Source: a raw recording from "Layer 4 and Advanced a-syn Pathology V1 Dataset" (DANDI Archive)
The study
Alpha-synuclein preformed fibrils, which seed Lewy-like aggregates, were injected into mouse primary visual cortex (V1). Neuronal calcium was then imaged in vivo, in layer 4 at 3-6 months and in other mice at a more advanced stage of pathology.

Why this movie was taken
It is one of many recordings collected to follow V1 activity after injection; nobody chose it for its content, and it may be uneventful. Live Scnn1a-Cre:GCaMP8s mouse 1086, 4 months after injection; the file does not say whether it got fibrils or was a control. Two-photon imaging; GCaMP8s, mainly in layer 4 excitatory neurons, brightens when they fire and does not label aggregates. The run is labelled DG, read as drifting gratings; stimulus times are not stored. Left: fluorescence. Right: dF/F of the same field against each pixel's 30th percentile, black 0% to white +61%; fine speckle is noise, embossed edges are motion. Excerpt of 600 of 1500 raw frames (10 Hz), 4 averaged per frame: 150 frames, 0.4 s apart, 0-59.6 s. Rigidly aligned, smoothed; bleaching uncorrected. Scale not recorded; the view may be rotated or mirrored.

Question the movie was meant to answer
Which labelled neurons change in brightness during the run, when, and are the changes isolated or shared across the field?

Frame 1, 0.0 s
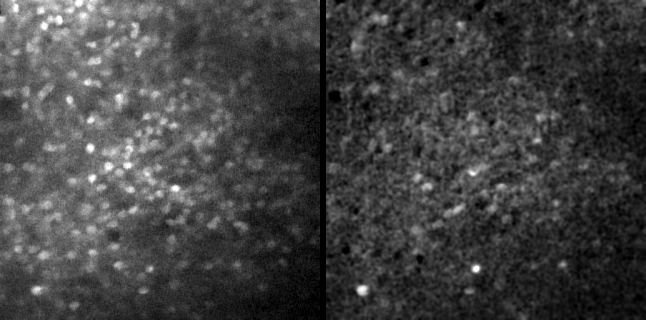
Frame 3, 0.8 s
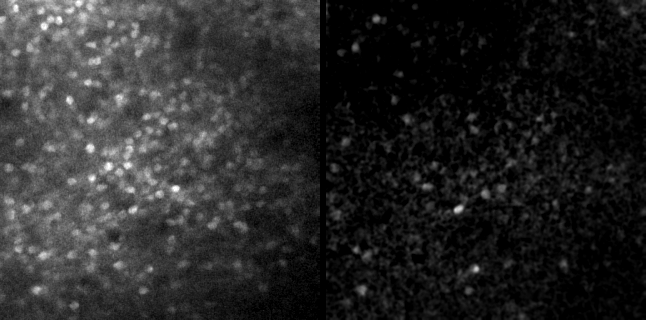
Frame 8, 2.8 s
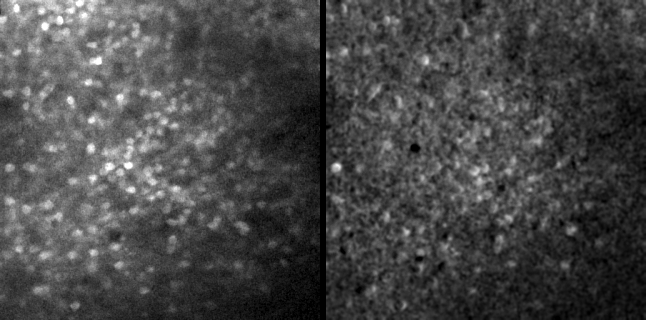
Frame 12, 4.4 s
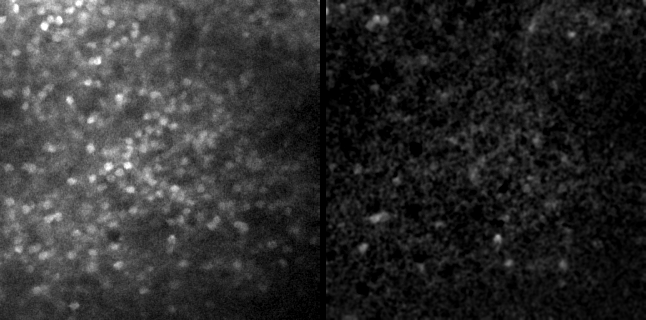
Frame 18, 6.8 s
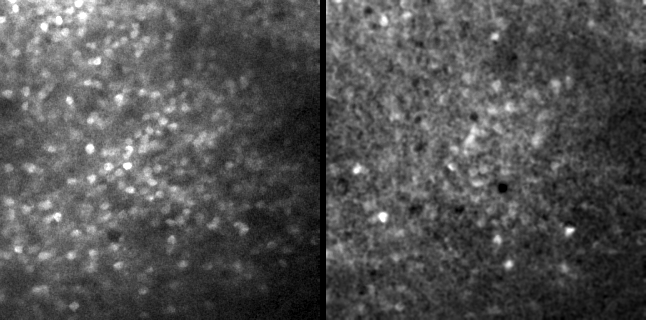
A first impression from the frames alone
The deepest dark somata are the same neurons that are most active at other times. The notes treat dark spots and bright bursts as separate stories, but the sheets put them in the same cells. The mid-field soma that is black at 2.8-4.8 s and 8.4 s is the one that dominates at 22.0, 38.8, 50.8 and 54.4 s. The lower mid-field soma dark at 6.8-10.0 s, and again at 17.6 s, stands out at 0.0, 32.0, 42.4 and 45.6 s. One upper soma is dark at 17.6-26.4 s but raised at 0.8-1.6 s and 30.4-35.6 s. The other is dark at 18.4-27.2 s but bright at 8.4, 40.0-42.4 and 59.6 s. Such cells swing both far below and far above their 30th percentile, as neurons switching between a tonically active and a nearly silent state would. Their dark periods fall at different times, which argues against one common focal shift. Small bright cells at the edge of the focal plane could still behave like this. If biological, these few cells have an unusually large dynamic range or a raised resting calcium; the reason is unknown.

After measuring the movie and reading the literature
Darkest cells are strongly fluctuating cells caught low
Four neurons in mouse visual cortex that look like black holes at some moments brighten at others, as expected for any strongly fluctuating cell measured against a mid-level baseline; nothing here shows an on/off switch or a disease effect.

What cannot be tested comes first. There is no z-stack, no spike record, no stimulus times, no injection status, and only 60 of 150 s. Two-state firing, raised resting calcium and any fibril effect are therefore untested.

What is seen: 4 of 4 named cells are black at some moments and raised at others. Of 294 somata they are the four deepest dips after division by local background (-26, -17, -16, -14%). At nearly all stated dark times each is among the lowest five cells; A at 8.4 s is only 16th lowest. Noise and cell-free tissue do not give such dips. 'Most active' holds for 2 of 4, A and D. Part of the blackness is relative: C and D stay near their own raw baseline while the surround is bright; B is the best true dip.

The dips are not shared with neighbours in this movie, residual motion is half a pixel or less, and motion, focus proxy and field brightness explain 11-34% of the variance. Single-cell calcium activity is the likely source (inference), though a one-cell focal effect remains possible.

The pairing of dark with bright needs no special cell type. These are high-variance cells (SD ranks 3-31 of 294), and random traces with each cell's own spectrum couple dips and peaks more strongly (rho 0.79) than the real ones (0.56), as in all five other movies. The baseline adds to it: with the 8th percentile the dips shrink to -7 to -16%. I first thought the cells were simply active most of the time; that fits A and B, but C and D are above mid-range only 31-35% of the time. Surrogates also predict 44 deep dips against 6 seen, so they show sufficiency only.

Switching is not supported: 1 of 5 cells tested is marginally bimodal (D, p 0.04, uncorrected), and A, B and C at their lowest still stand out more than 86-99% of somata do. Low power means it is not excluded.

Repetition is weak. Dip depth is stable between halves for A and D, not for B and C. In a spontaneous run of the same field, 2 of 4 (B, D) are again deepest of 302, but mainly in its last 12 s; without these they rank 4 and 22. D's neighbours then brighten by 11.5%, so a late focal change or population shift is possible.

No source paper was found. The nearest paper opened, PMC5289925, describes a stable highly active minority in V1; others concern baselines or shadowing. What remains new is small.

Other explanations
1. Two-state switching, tonic versus nearly silent: about 5%. Needed test is bimodality in the full 1500 raw frames, which cannot be run here. In this minute, against same-spectrum surrogates, 1 of 5 cells tested is marginal: D p 0.04 uncorrected; A 0.90 (saturated), B 0.46, C 0.51, E 0.26. At trough A, B and C still exceed the median soma contrast of 99, 86 and 90% of somata; only D falls low (18th percentile).
2. Focus or motion: about 8% as main cause. Needed test is a z-stack; not available. Residual shift is at most 0.5 px; motion, focus proxy and global brightness explain 11-34% of variance. Neighbours move +1.5 to +3.6% when the soma is darkest. C and D profiles keep their width; A's and B's broaden when bright, which display clipping can explain for A and in part for B. Against my reading: in the spontaneous run, when D and C are darkest their neighbours are 11.5% and 9.2% brighter, and in its last 8 s 30 of 302 cells are over 10% down and 36 over 10% up. A late focal change or population shift in that run is not excluded.
3. Shared state: the four are not fully independent. Pairwise correlations are 0.12-0.32 among A-D, and 0.63 between D and a fifth cell, E; B and D correlate 0.33 in the spontaneous run.
4. Bright background making somata look dark: a contributor for C and D. Field brightness has a 4.0 s rhythm, 44% of power here, 12-33% in the four other grating runs, 4% in the spontaneous run.
5. Vessel shadow: unlikely, since neighbours do not dim.
6. Visual tuning: untestable without stimulus times.
7. Fibril pathology or raised resting calcium: untestable; injection not stated.

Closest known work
Nearest opened: PMC5289925 (passages): highly active V1 excitatory neurons are stably modulated across 14 days. Same: an identifiable active minority. Differs: no dips below baseline. What is left as new is only that these particular cells look black when low, which the baseline choice largely explains.
PMC7092962 (passages): V1 including layer 4; vessel shadowing can give negative dF/F in weakly responding neurons. Same sign of signal; here the dark cells are strongly fluctuating and neighbours do not dim.
PMC8643497 (passages): GCaMP6s in a striatal alpha-synuclein seeding model; slow fluctuations removed with a sliding 8th percentile. Same disease setting; such processing would suppress these swings (inference), and none is reported in the passages read.
PMC6971207 (passages): Scnn1a layer 4 imaging; F0 from the minimal 5 s (two-photon) or 1 s (endoscope) bin in gray screen, under which dark somata would mostly vanish (inference).
PMC12415221 (abstract only): hyperactive and silent neurons under amyloid beta; separate cells, not one cell switching.

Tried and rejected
Bimodality fits: 1 of 5 cells marginal. Motion/focus regression and neighbour co-dimming. Noise and non-soma controls. Duty-cycle test: against the simple 'active most of the time' account for C and D. Split halves: stable for A and D, not for B and C. Partialling noise and contrast lowers down-up rho to 0.35 and cross-run rho of dip depth from 0.41 to 0.21; non-soma discs themselves give a down-up rho of 0.31. Stimulus-sequence recurrence: no clear cycle. rec_16238796, same mouse, did not align (r 0.04), so cells were not matched.
Processing: the 30th-percentile reference, taken over this 60 s excerpt of a 150 s run, can create or deepen 'dark' spots. Averaging four frames and smoothing hide fast events and make slow states look smoother. Rigid alignment leaves z motion. The left panel is 8-bit, gamma-inverted and clipped for A. None of these would make single cells dim on their own, but the black look and its depth depend on them.

